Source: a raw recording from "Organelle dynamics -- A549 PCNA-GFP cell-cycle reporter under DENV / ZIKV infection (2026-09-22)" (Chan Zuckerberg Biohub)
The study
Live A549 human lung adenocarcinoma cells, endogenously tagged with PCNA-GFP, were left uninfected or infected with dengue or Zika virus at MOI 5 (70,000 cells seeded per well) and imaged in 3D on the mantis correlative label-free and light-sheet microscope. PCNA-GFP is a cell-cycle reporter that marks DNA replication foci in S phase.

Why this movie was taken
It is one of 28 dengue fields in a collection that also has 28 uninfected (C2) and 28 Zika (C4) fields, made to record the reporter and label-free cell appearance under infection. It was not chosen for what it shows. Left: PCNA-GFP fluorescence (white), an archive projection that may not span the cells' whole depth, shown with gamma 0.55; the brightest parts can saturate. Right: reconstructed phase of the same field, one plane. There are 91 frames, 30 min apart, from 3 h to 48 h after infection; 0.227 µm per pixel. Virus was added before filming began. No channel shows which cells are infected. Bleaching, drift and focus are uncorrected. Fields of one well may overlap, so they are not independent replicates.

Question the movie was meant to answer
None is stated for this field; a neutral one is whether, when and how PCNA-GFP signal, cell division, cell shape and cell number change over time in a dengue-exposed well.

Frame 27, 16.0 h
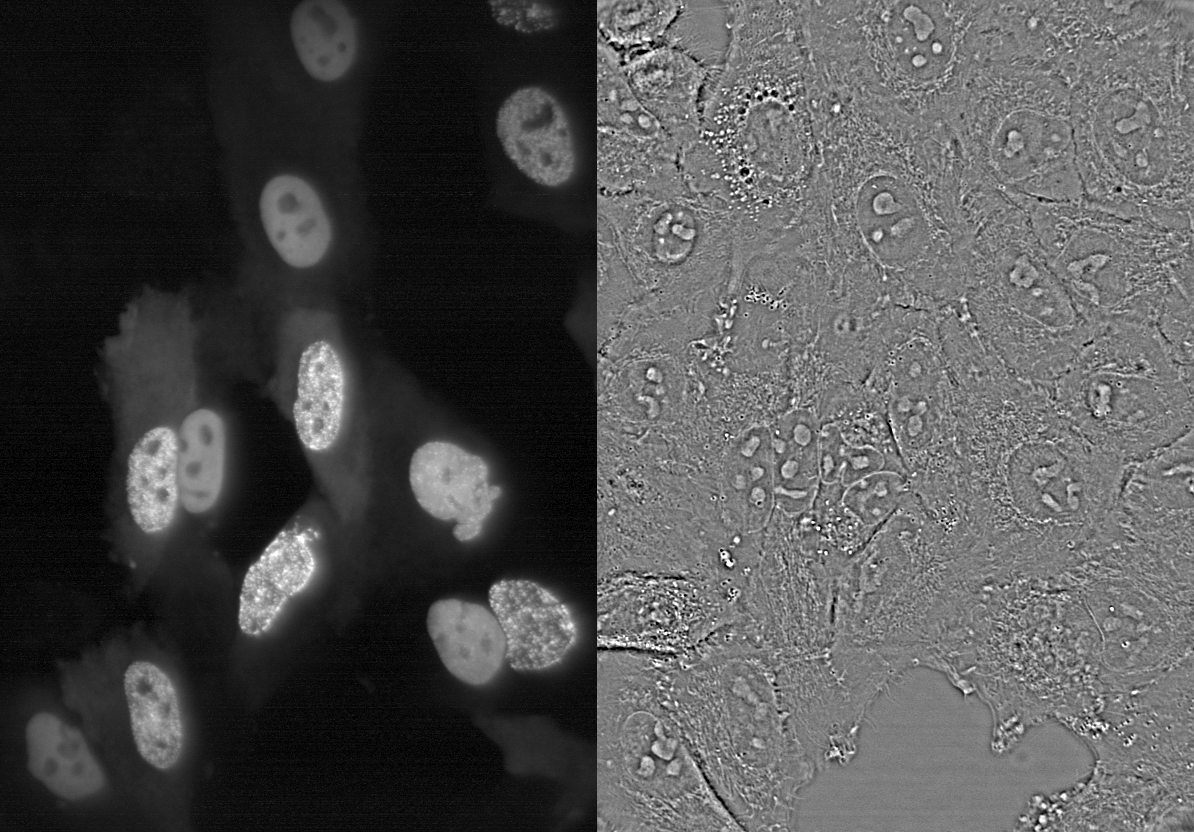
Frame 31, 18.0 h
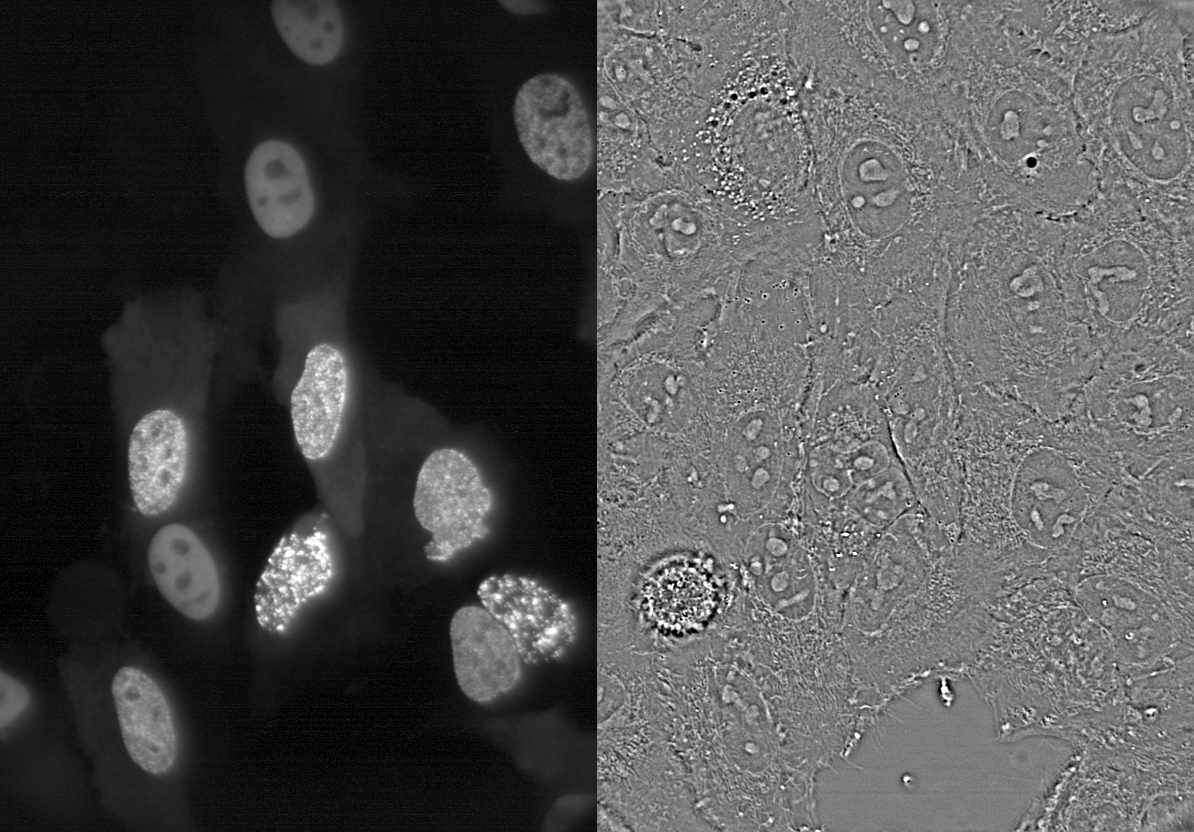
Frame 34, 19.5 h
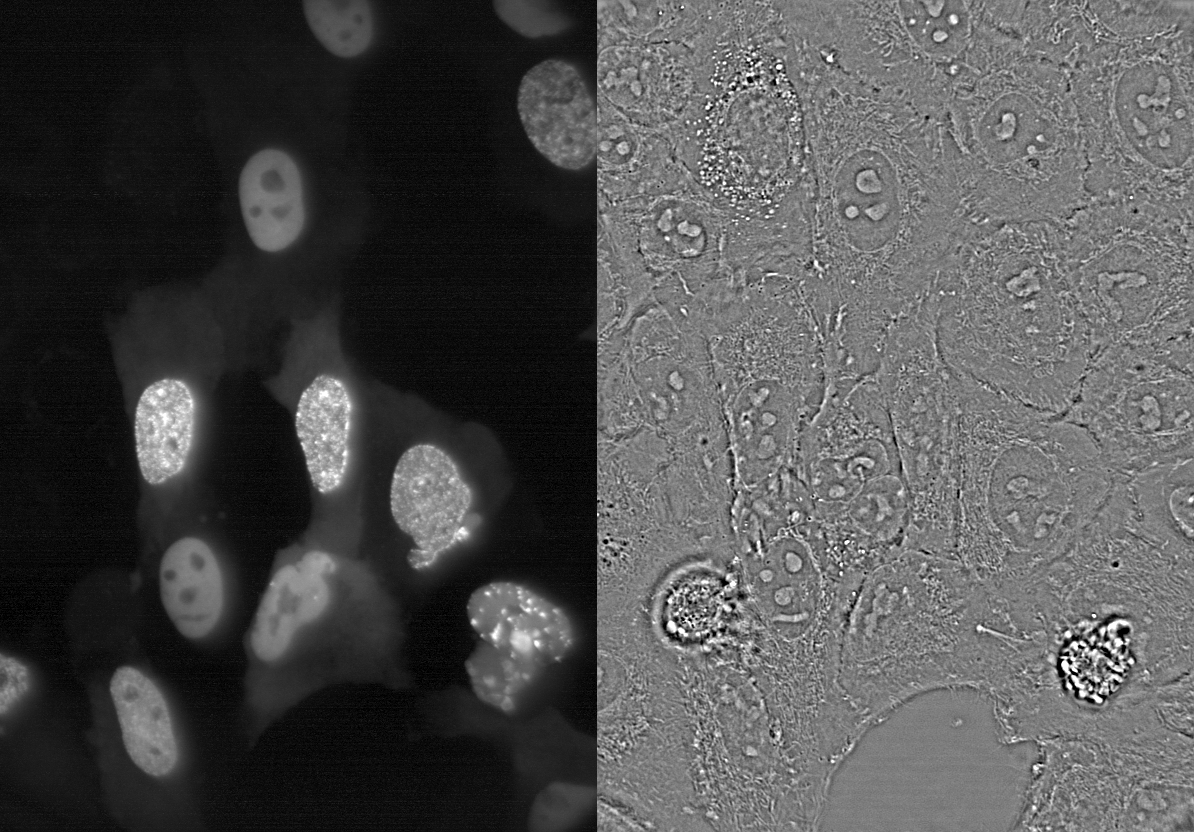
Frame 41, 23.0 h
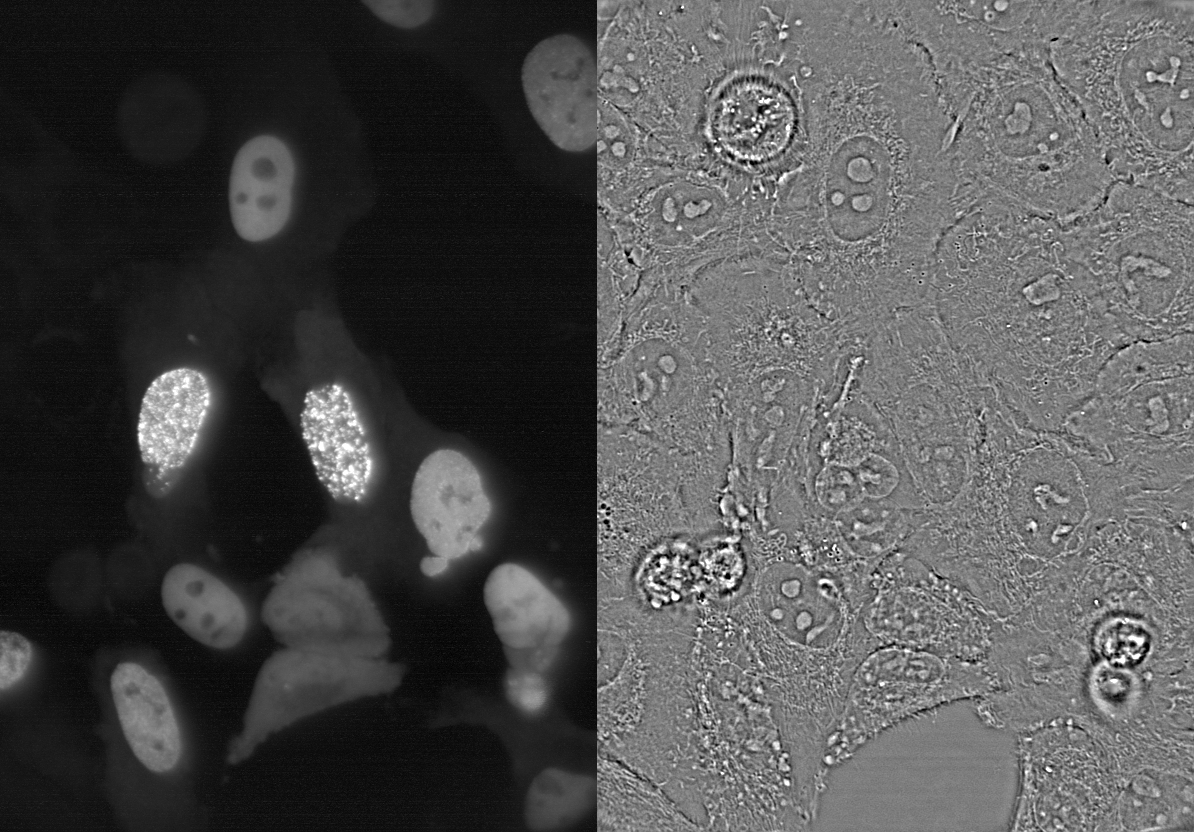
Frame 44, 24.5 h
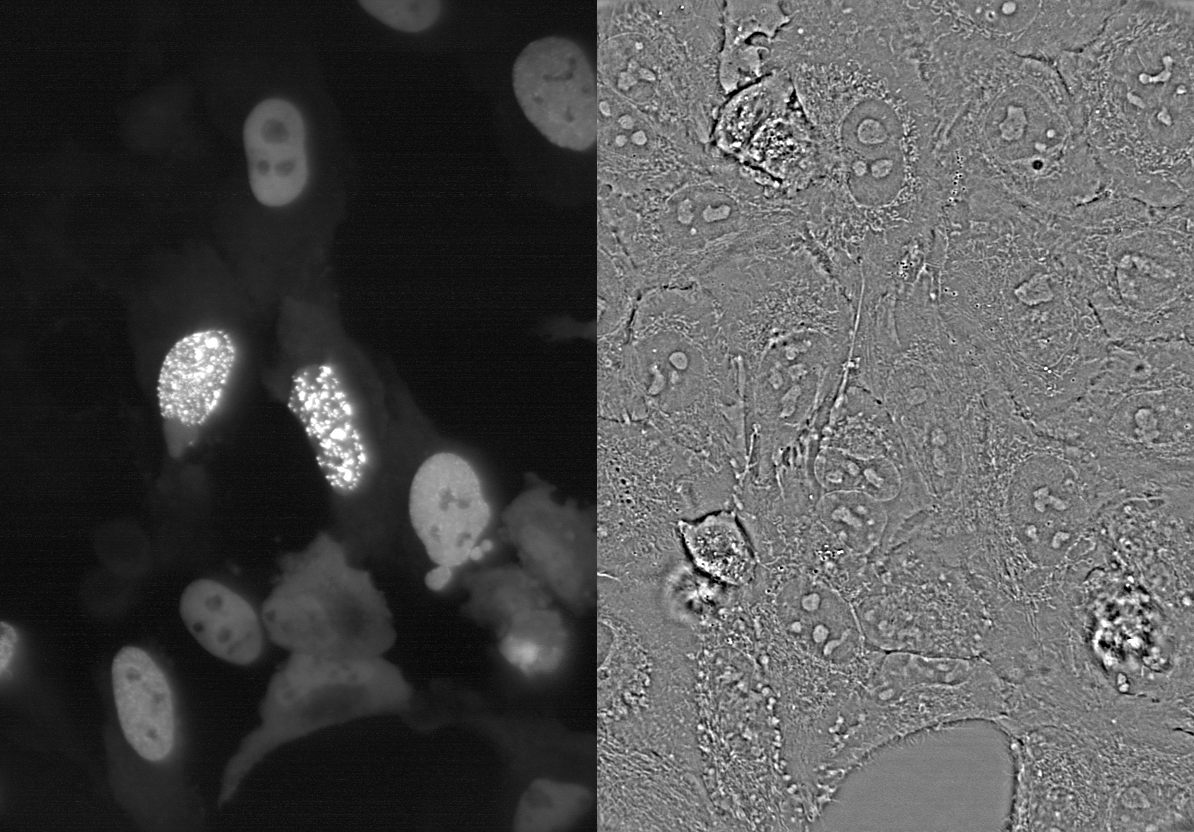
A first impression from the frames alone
Nuclear herniation in S phase, with PCNA leaking into the cytoplasm as replication ends, followed by apparently complete mitosis. Seen: in two cells, one pole of a replicating nucleus forms a bud poor in PCNA foci that lasts for hours. When the foci vanish, free PCNA fills the bud and then the cytoplasm, while nucleolar gaps remain. In the leftmost cell the nucleus and bud are already full of mostly free PCNA at 26.5 h with dim cytoplasm, and the cytoplasm floods only by 27.0 h. Clamp unloading alone therefore does not explain the leak; a barrier failure after unloading fits better. The right elongated cell ended S phase without an obvious bud or leak. Both leaking cells divided. Known: herniated envelopes can rupture in interphase. Inference: late-S or G2 changes, such as tension or lamina weakening, may set when the hernia opens. Regulated PCNA export is an alternative.

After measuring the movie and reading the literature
Two bulging nuclei leak PCNA as DNA copying ends
In two cells of one dengue-exposed field, a bulge formed on the nucleus during DNA copying and, within about half an hour of copying ending, part of the nucleus's PCNA suddenly appeared in the cytoplasm, yet both cells divided about two hours later; a hole in the nuclear envelope is likely but was not tested.

Two of four scorable S-phase exits in this field combined a nuclear bulge with a strong PCNA leak; none of 22 exits in other movies did. What caused it is not tested: there is no import reporter, no lamina marker, no infection marker, and frames are 30 min apart.

PCNA sits on chromatin as foci while DNA is copied and is set free when copying ends. In both cells a bulge at one pole first held weak foci or was focus-poor, then became smooth. It held 74-149 units of PCNA against 7-40 in the cytoplasm, so it was still enclosed.

In the leftmost cell the foci dissolved first: at 26.5 h nucleus and bulge stood at 448 and 537 and the cytoplasm near 30. Half an hour later the nucleus was 283 and the cytoplasm 72-78; the nuclear pool fell 35% and the surrounding pool doubled. In the other cell unloading and leak share one interval, so their order is unknown. Afterwards the cytoplasm stayed level until each cell rounded and divided about two hours later, although the first cell's nucleus lost a further 11%.

The neighbour on the right left S phase one frame before the leftmost cell with no rise. A brief partial rupture, probably at the bulge, is the best explanation. The hole, its place and its resealing are inferred.

Several measurements cut against a stronger claim. Small cytoplasmic rises at S exit are common: 6 of 16 uninfected exits rose 1.28-1.78-fold, against 2.25 and 2.38 here, and in absolute terms much less. One smooth uninfected nucleus lost about a quarter of its PCNA just after unloading while its cytoplasm rose from 21 to 31-35, so neither virus nor a visible bulge is needed for a weak leak. A budded neighbour did not leak at all. The leftmost cell's cytoplasm had begun to creep up before unloading. The non-leaking neighbour lost 16% of its total signal, and only 39% and 63% of the lost nuclear PCNA was recovered in the cytoplasm; projection, focus and clipped foci can distort these amounts, though not easily the doubling beside a steady neighbour. Finally, bound PCNA hides earlier ruptures, so the timing at S exit is partly built into the reporter.

The nearest paper opened shows blebs forming first, rupturing, resealing and lasting to mitosis; another shows S and G2 nuclei are more sensitive to envelope stress. What remains is the placing of bulge and visible leak by a replication marker, in two cells. It deserves a 2-5 min repeat with an NLS reporter in uninfected and infected cells.

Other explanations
1. Unloading alone with an unchanged envelope, about 10%. Against: B is unloaded at f48 with dim cytoplasm; R and 22 other exits lack a rise of this size. For: A's unloading and leak share one interval, and 6 of 16 uninfected exits show small ring rises (1.28-1.78x), so a minor part of the rise may be ordinary.
2. Regulated export or loosened pores without a hole, about 17%. For: the smooth, budless uninfected nucleus in 0010 fell 373->283 while cytoplasm rose from about 21 to 31-35 between f68 and f69, 3 frames before mitosis was seen at f72; B's cytoplasm crept up before f48; dengue is reported to reduce nucleoporins (PMC7354628). Against: abrupt step then plateau, absent in R.
3. Early prophase or NE breakdown, about 3%. Nucleoli, outline and nuclear enrichment persist until rounding.
4. Overlapping cell or debris mistaken for a bulge, about 2%. It is continuous with the nucleus, first carries foci, then fills and empties with it.
5. Focus, projection or saturation artefact, about 3%. It could distort amounts: 37-61% of lost nuclear signal is not recovered in the box, and clipped foci make A's f33 value an underestimate. It does not readily make cytoplasm double while R stays steady.
6. Dying cell: rejected, both divide.

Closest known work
NEAREST OPENED: PMC13761373 (passages), Nuclear blebs are rupture-prone plastic deformations. NLS-GFP time-lapse in MEFs and HT1080: over 80% of blebs form before rupture, repair takes about 10-15 min, many blebs last to mitosis. Same: bulge first, abrupt leak, then division. Differs: blebs there mostly form within 12 h after mitosis (G1), without a replication marker. Left as new: only that a replication marker places the bulge in S phase and the visible leak within about 30 min of S exit, in 2 cells.
PMC10329659 (passages): G1 glioblastoma cells resist nuclear-envelope stress better than S and G2 cells. Differs: Transwell constriction, fixed gammaH2AX readout.
PMC12669966 (passages): bleb rupture and lamin B1 loss with NLS-GFP; rupture not resolved by cycle phase in the passages read.
PMC4962089 (opened; no match for cell-cycle words or PCNA): spontaneous ruptures in lamin A/C-deficient cells.
PMC7354628 (passages): dengue and Zika reduce nucleoporins in Huh-7; cites Zika nuclear extrusion sites and kidney-shaped nuclei. Fixed cells, no rupture event.
PMC11883270 (abstract only): blebs have about half the DNA density, consistent with a focus-free bulge.
PMC5464964 (abstract only): endogenous tagged PCNA as a cell-cycle reporter.
Bunner et al. 2026, G1-to-G2 changes in nuclear and actin mechanics and nuclear integrity: seen only as a reference in PMC13761373, NOT opened; it could already cover the timing.

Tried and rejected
Generic leak detector over 5 movies: recovered both known cells (positive control); other hits were a mitosis (0010 f18-19), dying or small poorly segmented objects, and the weak uninfected event. Strict S-exit cohort: one main-movie hit (f67) is an apoptotic body and is excluded; most of the 22 other exits were scored automatically and not each checked by eye, and small-solidity ones may be touching nuclei. Cell C's 80th-percentile ring rise from f44 on was rejected as neighbour contamination. B's bud value at f43 (514) lay on foci and was not used. Defective daughters as a result of the leak: rejected, since R's look similar. The phase panel does not clearly resolve the bulges. No test of dengue against uninfected: 2 cells of one field.

